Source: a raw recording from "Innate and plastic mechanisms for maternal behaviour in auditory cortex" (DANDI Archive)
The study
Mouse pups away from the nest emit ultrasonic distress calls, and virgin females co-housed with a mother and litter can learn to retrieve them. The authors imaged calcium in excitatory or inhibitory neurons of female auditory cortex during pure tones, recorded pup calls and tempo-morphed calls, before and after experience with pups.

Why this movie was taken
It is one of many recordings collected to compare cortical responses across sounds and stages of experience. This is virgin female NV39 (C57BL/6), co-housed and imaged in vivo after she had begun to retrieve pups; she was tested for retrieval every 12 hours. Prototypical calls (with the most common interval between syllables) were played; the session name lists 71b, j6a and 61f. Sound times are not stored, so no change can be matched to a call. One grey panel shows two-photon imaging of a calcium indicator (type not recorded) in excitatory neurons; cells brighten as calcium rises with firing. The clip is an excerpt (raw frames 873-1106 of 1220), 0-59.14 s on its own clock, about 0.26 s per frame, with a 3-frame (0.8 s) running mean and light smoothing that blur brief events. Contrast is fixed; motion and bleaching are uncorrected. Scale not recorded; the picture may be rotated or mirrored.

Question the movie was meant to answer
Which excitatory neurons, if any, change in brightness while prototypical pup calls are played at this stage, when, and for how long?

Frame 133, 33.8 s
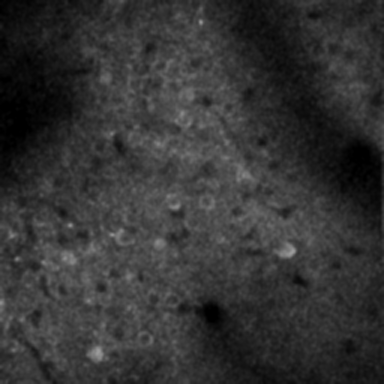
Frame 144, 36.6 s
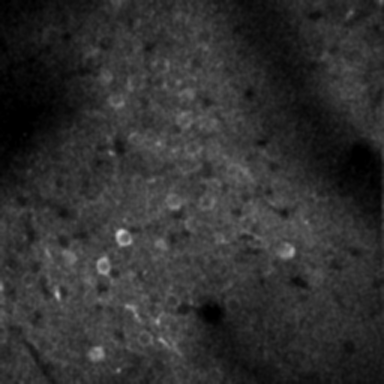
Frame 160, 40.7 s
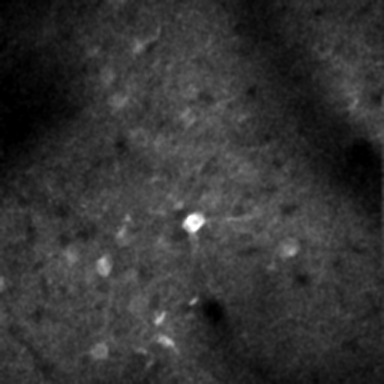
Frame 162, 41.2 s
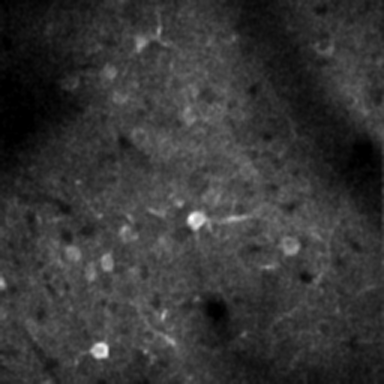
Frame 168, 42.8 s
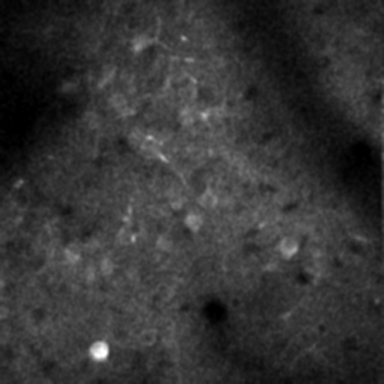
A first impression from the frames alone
One fixed set of neurites lights up repeatedly, roughly every 5-6 s in the second half. Seen: segments in the same places are bright at about 30.2, 35.3, 40.5, 45.6 and 52.2 s, and some are faintly bright at 57.6 s. Steps are about 5 s, except one of about 6.5 s. The two vessel-edge dots match best at 35.3, 40.5 (one dot) and 52.2 s. The notes treat these as separate events. Inference: a repeating input, possibly the call presentations, may drive this arbour more regularly than any soma, because thin processes can show small calcium entry that somata hide. The sampling is sparse and the regularity was noticed afterwards, so chance is a real alternative. So is intrinsic slow rhythm, or breathing motion aliased by the roughly 3.9 Hz frame rate; some movement occurs near 30 and 40 s.

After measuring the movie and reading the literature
Scattered fibre pieces flash together; no firm beat
A few short nerve-fibre pieces in a mouse's auditory cortex light up together in two separate recordings, most likely because they belong to one neuron whose cell body was not found, while a 5-6 second beat is at best a weak hint.

What could not be tested comes first. Nothing was traced, sound times are not stored, and only 59 of about 312 s were available. Both the one-cell account and any link to calls are therefore inference.

What is seen is co-activation. A bright spot and a diagonal piece near the lower ring cell flash together nine times (r 0.95). The upper vessel-edge dot joins at 8 of 9 events, the lower dot at 6, two pieces below at 8 each and a thin far process at 7; chance is about 1.7. The long diagonal, the right stub and a nearby short segment join at 1-2 of 9, so the reader's set mixed separate processes.

The same plane was recorded again in rec_15980990. Of 12 events there, the near sites join at 7-8, against 2.3 by chance; the far process joins at only 5 (p=0.053). That is one of one repeat. Some peaks occur alone at the two vessel dots, so sharing is strong but not complete.

Motion is a real concern: four of nine events coincide with displacement of 1.6 px or more. Yet five do not, and in still frames alone the upper dot correlates at 0.96. The three nearest rings dip slightly, so some focus effect may remain. The running mean blurs and strengthens correlations, but control processes with the same treatment stay separate.

The beat is not established. The reader's stills skipped the event at 37.9 s; with it, second-half intervals have a CV of 0.36, and autocorrelation matches random placement (p=0.35). Against my reading, pooling both recordings gives a preferred period of 5.4 s (p=0.0085 or 0.02). This fades when only larger events count (p=0.09-0.27), and the second recording's autocorrelation at that lag is negative. Moreover, 4 of 34 and 7 of 46 other active sites score as high. I call it a weak hint, found after several uncorrected tests. The claim that this arbour is more regular than any soma is not supported.

My explanation, about 80% likely, is that branches of one neuron cross this plane. No matching soma was found among four bright cells or 57 soma-sized sites. Shared input to several cells is the main rival.

Such behaviour is known: branches of one layer 5 cell in visual cortex correlate at 0.92 (PMC6974354), and grouping pieces by correlation is established (PMC12121936). Only this instance is new. The source paper could not be opened, so absence there rests on the record.

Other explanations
1. Regular drive near 5-6 s (call clock or intrinsic rhythm): about 12%, raised after the extra tests. For: pooled event times prefer 5.4 s in both movies (R 0.61 and 0.49), joint p=0.0085 (uniform) or 0.02 (interval shuffle); 6 of 19 intervals lie at 5-6.1 s against 2.0 expected, p=0.013. At low event thresholds joint p is 0.008-0.036, and with period fixed at 5.4 s 990 alone gives p=0.01-0.02 at two thresholds. Main also has its top spectral peak at 5.4 s and an autocorrelation of 0.26 at 5.1 s. Against: with larger events only (prominence 20-30) p rises to 0.09-0.27; fixed 5.4 s in 990 is p=0.10-0.21 at the other thresholds; 990 autocorrelation is -0.12 and its spectral peaks are at 9.9 and 4.0 s; second-half autocorrelation in main p=0.35. Several tests and thresholds were tried without correction. The test found a planted 5.4 s clock (80% reliable, 0.4 s jitter) in 200 of 200 runs.

2. More regular than any soma: not supported. 4 of 34 other sites in main and 7 of 46 in 990 score at least as high in the 4.5-6.5 s band, somata and neurites mixed. The upper dot in 990 has a fairly low interval CV, 0.28, but soma site (103,262) has 0.24.

3. Calls at irregular times or unreliable answers: not separable from ongoing activity, about 30%, compatible with one cell.

4. Motion or depth change as main cause: under 5%. 4 of 9 main events do coincide with >=1.6 px displacement, but the correlation survives in still frames, and three of four control processes do not follow.

5. Several cells sharing input: about 15%. The far process and lone peaks leave room for it.

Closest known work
Nearest: PMC6974354 (opened, passages). Tuft branches of single layer 5 cells in awake mouse V1 correlate at mean r=0.92 (25 fields, 14 neurons), an example branch of another neuron at 0.13, branch-specific events under 3%. Same: separate in-plane pieces with near-identical transients. Differs: sparse labelling, z-stack tracing, 120 Hz, no pup calls. What is left as new: only this instance in auditory cortex of a retrieving virgin.

PMC12121936 (opened, passages): one neuron can appear as disconnected distant ROIs; groups them by zero-lag correlation, threshold 0.8. Differs: hippocampal axons.

PMC9233502 (opened by keyword, only reference-list text returned; abstract): auditory cortex L2/3 tuft and basal dendrites after fear learning; the abstract mentions no such set or rhythm.

PMC8387235 (opened, passages): same co-housing model, call responses by units and photometry; no neurite data in passages seen.

A search for slow periodic dendritic activity gave no matching 5 s neurite rhythm in titles and openings.

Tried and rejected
Registration failed on a library argument, redone in a check. One single arbour including the long diagonal: rejected. Parent soma: none found among 4 bright somata or 57 soma-scale sites. Motion as main cause: rejected in still frames.

Period tests, all of them: second-half interval CV p 0.001-0.014 without the 37.9 s event, 0.015-0.37 with it, depending on refractory time; best-period p=0.13, 0.38 and 0.15; autocorrelation p=0.35; Rayleigh main 0.08, 990 0.10; pooled 0.0085/0.02 and interval count 0.013; pooled over six thresholds 0.008-0.27. Conclusion: not established, not excluded. Field-wide onsets showed no consistent trial clock: 20 frames z -0.7/1.2, 40 frames 0.1/0.8; main had a weak 5.5 s excess, z 1.9.

The count of co-active sets across movies is not used as evidence of neurons: it mixes somata and motion, and in main 11 of the 89 pairs' count also arose after time shifts.

Averaging: the 0.8 s running mean broadens events and raises correlations everywhere, and sites more than 15 px apart are beyond the 0.9 px smoothing. The controls had the same processing and did not join. The 59 s excerpt of a 312 s recording cannot settle a rhythm. It is one optical section, so out-of-plane connections are invisible.

